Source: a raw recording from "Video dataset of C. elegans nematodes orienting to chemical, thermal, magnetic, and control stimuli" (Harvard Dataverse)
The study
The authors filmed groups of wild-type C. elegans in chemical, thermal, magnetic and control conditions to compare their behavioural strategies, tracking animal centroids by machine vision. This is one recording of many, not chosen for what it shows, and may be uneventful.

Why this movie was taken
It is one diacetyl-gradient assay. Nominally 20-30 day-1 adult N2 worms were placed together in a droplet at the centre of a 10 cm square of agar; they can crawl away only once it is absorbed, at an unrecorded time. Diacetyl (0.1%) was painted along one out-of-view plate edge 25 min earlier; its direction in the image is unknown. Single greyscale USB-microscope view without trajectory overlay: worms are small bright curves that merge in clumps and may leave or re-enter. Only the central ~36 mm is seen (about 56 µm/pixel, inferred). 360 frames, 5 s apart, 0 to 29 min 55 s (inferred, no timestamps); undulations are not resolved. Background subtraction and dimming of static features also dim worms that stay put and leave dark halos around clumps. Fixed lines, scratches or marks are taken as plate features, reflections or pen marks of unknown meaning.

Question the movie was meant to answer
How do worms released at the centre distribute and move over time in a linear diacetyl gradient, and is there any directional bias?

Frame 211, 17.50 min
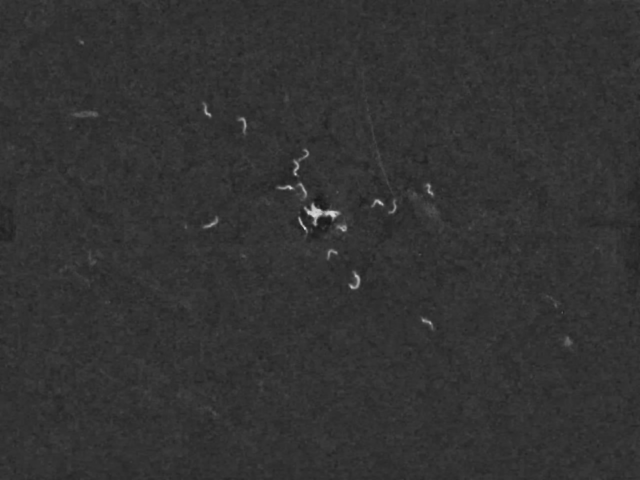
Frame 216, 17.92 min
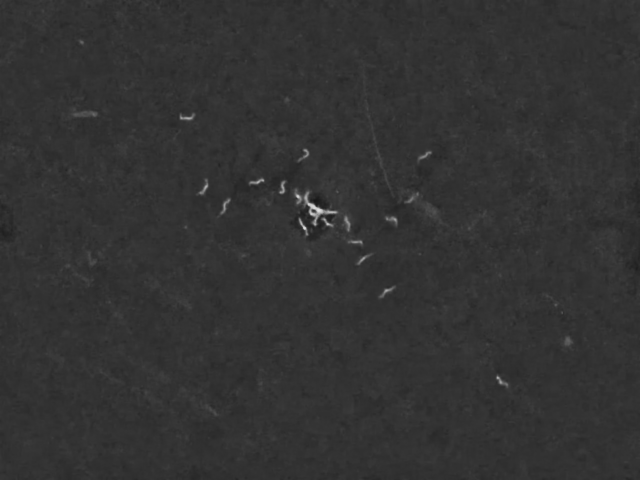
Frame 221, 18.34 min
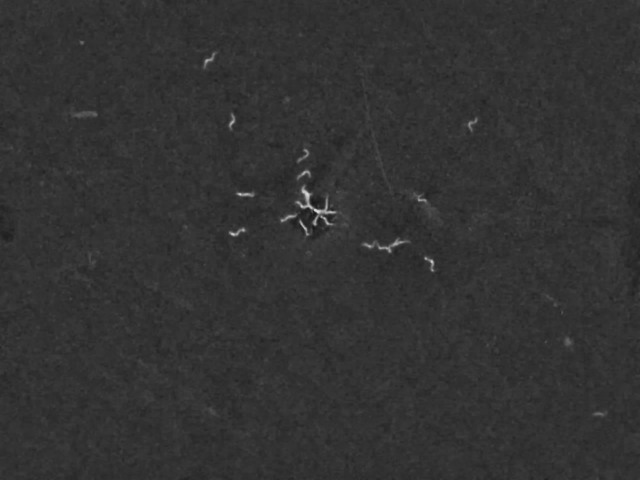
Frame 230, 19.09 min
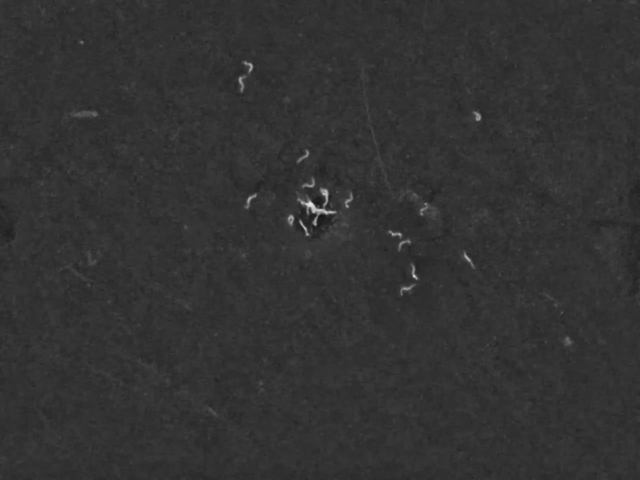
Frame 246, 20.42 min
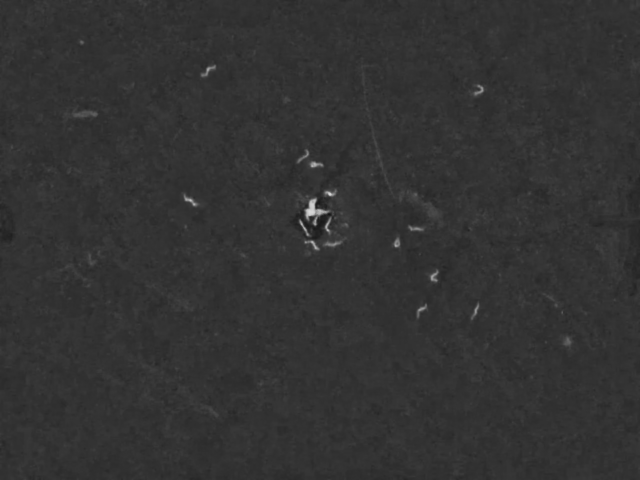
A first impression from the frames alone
Free worms repeatedly pair up, and a loose subgroup shifts outward while its members stay close together. Frames: worms lie end to end at 18.34 min. Two C-shaped animals face each other at 18.75 min. Close pairs appear at 19.09, 19.59, 20.50, 21.09, 21.34, 22.17 and 22.50 min, while their location moves several millimetres outward. Each contact is brief, but proximity keeps recurring on largely empty agar, well beyond any droplet film. Knowledge: N2 adults normally aggregate little, although worms do sense secreted ascarosides. Inference: trail-following, short-range chemical or touch attraction, or shared use of a groove or moist track could keep them near one another. Chance meetings among worms leaving in the same sector remain the simplest alternative, and identities may swap at contacts.

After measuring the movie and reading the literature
Worm meetings no more frequent than chance
Several worms that left the release point on the same side kept meeting, and two stayed within 4.5 mm for 12 minutes, but simulated worms that ignore one another, given the same starts, speeds and drift, meet about as often.

First, what speaks against the finding: the test it needed, contacts compared with worms that ignore each other, came out at chance, in this movie and in 4 of 4 other movies that could be tested, three of them only weakly. The preprint could not be read, and the odour direction is unknown.

What is seen is real. After the clump loosens at about 17 min, seven tracked worms occupy the right of the image. About four line up or touch around 18.3 min, and over the next four minutes pairs form and break farther out, in contacts of 5 s to 1 min. But it is not one travelling group: two worms go back, two separate and leave, one stops. Only 2 of 7 stay near each other, within 4.5 mm for 12 minutes, while shifting 8-11 mm.

To ask whether worms must sense one another, I kept each worm's start, timing, speed and drift and reshuffled its steps. There are 72 pair-frames within 1.2 mm against 64-69 expected, and 12 encounters against 10-11 (p 0.34-0.40). With end points fixed as well, expectation is 44 frames (p 0.10-0.12). Closeness declines slowly when one track is shifted in time, as for slow worms sharing the same ground. An excess over paths rotated about the hub shows only that worms leave in the same sector.

Three things lean the other way. The longest association has p 0.04-0.09. Pair 7-14, picked because it looked close, has p 0.003-0.055; scanned over all pairs, the closest has 0.11-0.33. And worm 9 runs along worm 10's path for 3.6 mm about 2.5 min later (p 0.04 in seven tracks, 0.07-0.09 in all), although total path re-use is ordinary. With this many statistics and no correction, these are leads at most. The contact count would catch a simulated attraction of 0.12 mm per frame in 88% of runs but 0.03 mm in only 25%, so weak interaction remains possible.

Processing could not have made the pairs, which are visible in single frames, but 5 s sampling, label swaps and dimmed static features limit tests of trails or moist tracks. Picking stills of pairs could make the association look stronger than it is.

The simplest account, about 80%, is independent slow walks launched into one sector. The cause of the shared drift is untested. The nearest paper opened shows worms travelling together after colliding in very dense cultures; nothing new is established here.

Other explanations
1. Weak attraction, alignment or sticking (about 9%). For: 9-14 lasts; one 1-min contact; 0-lag contact 5.5% vs 4.1% at 30 s. Against: totals at chance; step correlation 0.15-0.22 at 30 s, shift p 0.07-0.19. A water film cannot be seen at this scale.
2. Trail-following (about 7%). For: worm 9 runs along worm 10's earlier path for 3.6 mm about 2.5 min later (10 at frames 222-226, 9 at 252-256), p 0.04; mean distance of 7-14 is smaller at 60 s delay (2.17 vs 2.65 mm). Against: one event; total path re-use is ordinary (18.3 vs 14.5 mm, p 0.17-0.25; all worms p 0.21-0.25) although a planted retracing worm was detected clearly (p<0.01); no consistent delay over pairs.
3. Groove or moist track (about 3%). The averaged image shows no line under the 9/10 stretch, but a bright smudge and fine texture lie nearby, static features were dimmed by processing, and moisture is not visible. Not excluded.
4. Artefact (about 1%): pairs are visible in single frames.
5. Taxis to diacetyl may cause the shared drift and fits the best explanation; untested.

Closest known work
Nearest opened: PMC6379388 (Sugi 2019, passages). Same: two worms tracked moving together for at least 620 s after colliding, with attachment by surface tension. Differs: very dense cultures, dauers, bodies joined; here worms stay mm apart and separate.
PMC6522220 (Ding 2019, passages). Same: N2 groups, pair distances compared with models; N2 disperses after transient aggregation. Differs: on food, 40 worms.
PMC12665682 (review 2025, passages): describes N2 as solitary and dispersing on food; no sparse off-food N2 pairing in the passages read.
PMC7202895, PMC8260229, PMC5543152: search openings only; different phenomena.
Left as new: nothing established.

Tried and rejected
Rotating tracks about the hub gives an excess (74 vs 32 frames under 1.2 mm, p 0.02), but this null destroys the shared sector, so it shows only that worms leave together on one side; LINTTX_1 likewise (p<0.005); LINCTRL_3 and LINCTX_9 p 0.055-0.155. Single-worm rotation has the same flaw. Step correlations of pairs 5-14 (0.46, shift p 0.00, but no contacts under 2 mm) and 9-10 (-0.45) are isolated among the pairs tried. Speed vs neighbour distance shows no rule (0.062 mm/s closest, 0.022 at 2-3 mm, affected by stalled worm 10). Planted follower: contact-frame p 0.02-0.085, longest bout 0.005-0.175; longest bout has low power for simulated attraction (0-25%). Tracker limits: 2.5 mm hub disc excluded, merged worms split by assumption, LINCTX_9 grid lines filtered out.

